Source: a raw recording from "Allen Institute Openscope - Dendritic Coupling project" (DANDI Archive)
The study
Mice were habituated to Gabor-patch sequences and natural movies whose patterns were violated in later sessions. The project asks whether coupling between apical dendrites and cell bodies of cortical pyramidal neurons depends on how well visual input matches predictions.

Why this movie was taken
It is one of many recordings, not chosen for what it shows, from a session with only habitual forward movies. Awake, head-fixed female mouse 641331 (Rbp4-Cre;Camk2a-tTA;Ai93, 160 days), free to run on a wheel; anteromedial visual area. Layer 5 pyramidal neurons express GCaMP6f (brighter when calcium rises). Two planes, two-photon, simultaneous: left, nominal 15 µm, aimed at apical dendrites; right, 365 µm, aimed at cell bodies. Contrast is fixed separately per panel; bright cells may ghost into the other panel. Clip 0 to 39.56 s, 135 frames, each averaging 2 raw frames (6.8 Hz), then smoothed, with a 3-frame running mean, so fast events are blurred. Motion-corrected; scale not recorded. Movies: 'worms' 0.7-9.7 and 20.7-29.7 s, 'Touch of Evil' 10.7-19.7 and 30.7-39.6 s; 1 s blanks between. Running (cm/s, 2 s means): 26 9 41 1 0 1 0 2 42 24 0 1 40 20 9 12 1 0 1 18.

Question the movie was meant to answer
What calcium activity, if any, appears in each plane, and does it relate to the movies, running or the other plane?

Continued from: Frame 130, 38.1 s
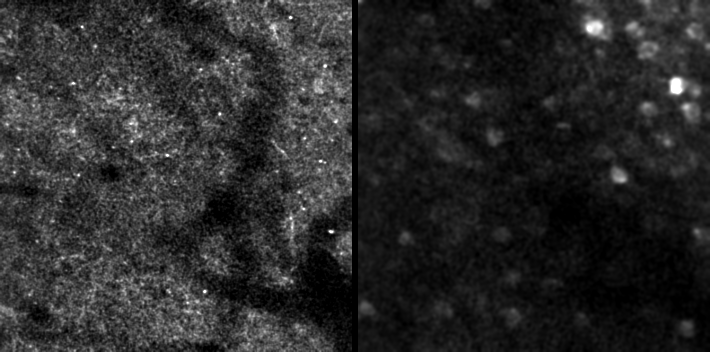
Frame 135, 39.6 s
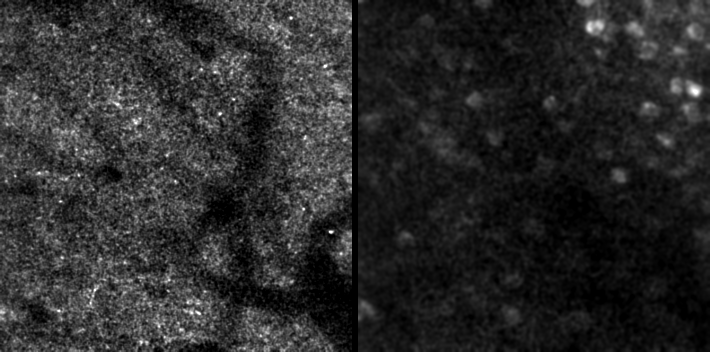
Activity passes between touching cluster neurons as the clip ends during a second film and renewed running (mean 18 cm/s). The bursting soma loses calcium from 38.4 s, and at 38.7 s its previously quiet neighbour jumps, staying bright to 39.6 s. Both keep their positions, so two separate spike trains are likelier than one cell sliding out of view. The neighbour also rose near this point in the film's first showing (from 18.3 s), again with a soma at the plane's edge, so it probably follows the film while its partner does not. A small profile nearby flares briefly around 38.7 to 39.0 s.

The isolated soma below the cluster peaks near 38.7 s and then declines, whereas the tuft segments beside the dark band weaken by 38.7 to 39.0 s. Their joint rise and quicker dendritic fall fit one neuron, but unrelated cells remain possible. A branching neurite elsewhere emerges by 39.3 s. It was one of the many branches lit at 18.6 s, and a few others from that set glow weakly too, so only part of the earlier tuft event returns.

Overall, several somata follow the films and film offsets whether or not the mouse runs. Soma and tuft overlap only loosely, and this clip establishes no reliable coupling between the two planes.

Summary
Layer 5 pyramidal neurons collect local and feedforward input near the soma and feedback input in the layer 1 tuft. Spikes, dendritic calcium spikes or synaptic input can raise calcium, which GCaMP6f reports. Here, somata fired sparsely. Strong, probably bursting, cells appeared at 1.2, 6.5, 15.4-15.9, 26.0-26.6, 33.4-34.2 and 37.5-38.1 s, and touching neighbours often differed. Much of this somatic activity followed the screen. A cluster-side soma and a dim edge soma rose at all three film offsets, and several cells rose at the same points in both showings of 'Touch of Evil'.

Tuft branches lit in short episodes. Groups lit at 0.9-1.8, 2.4-3.0, 7.1-7.7, 18.3-19.2, 23.0-23.6, 28.6-29.5 and 29.8-30.4 s, and single branches at 12.1-15.4 and 16.2-17.1 s. About six branches lit together both at 2.4-3.0 and at 18.3-19.2 s. Branches usually cleared within about a second, whereas some somata stayed bright longer, as expected if thin dendrites remove calcium faster, though continued spiking would also fit. Steady puncta stayed within about 8% of their usual brightness, so depth movement does not explain the main events, though small shifts cannot be excluded.

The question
Largely answered for cell bodies, partly for the tuft. Calcium activity is clear in both planes. The deep plane relates to the films: its pattern of active cells resembles itself best at a delay of 20.1 s, the film repeat interval, and 8 of 30 somata followed the two 'Touch of Evil' showings closely (correlation above 0.7). 'Worms' repeated less, in a few cells. The same offset responses appear in these cells in another recording of this mouse two days later. Running differed between the 'Touch of Evil' showings (42 against 1 cm/s at 16-18 and 36-38 s), so it is not required; whether it changes event rates is unresolved. The tuft showed no clear repeat with the films. The planes sometimes rose together (1.2, 18.3, 23.0, 38.1 s), but somata also burst without a visible tuft partner (26.0, 34.0 s). No trunk links them, and ghosting and smoothing limit pairing and timing.

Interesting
First, film-locked cells changed gain: one soma rose strongly at 15.6 s and about a quarter as much at 36.0 s, while others repeated almost exactly. Movie responses in primary visual cortex keep their timing but vary in gain (PMC8397750). Confidence in locking is high, in the cause of gain changes low. Many repeats with pupil tracking would test arousal; blanks of different lengths and brightness would test the offset response.

Second, three thin tuft segments lit with one isolated soma at 9.4 and 38.4 s, but not at 33.7 s, when it was about as bright as at 9.4 s. This could be one neuron whose coupling varies; about 40% of layer 5 somatic events fade before the tuft in primary visual cortex (PMC6974354). Confidence is moderate in the pairing, low in shared identity. Tracing one sparsely labelled neuron from soma to tuft, with dendritic inhibition blocked, would decide.

Third, touching cluster neurons differed: one burst at 15.4, 33.4 and 37.5 s and at film offsets, while its neighbour rose late in both 'Touch of Evil' showings. Different inputs or local inhibition could explain this. I am confident of their independence, but not of the cause. Mapping their inputs, or silencing interneurons, would test it.

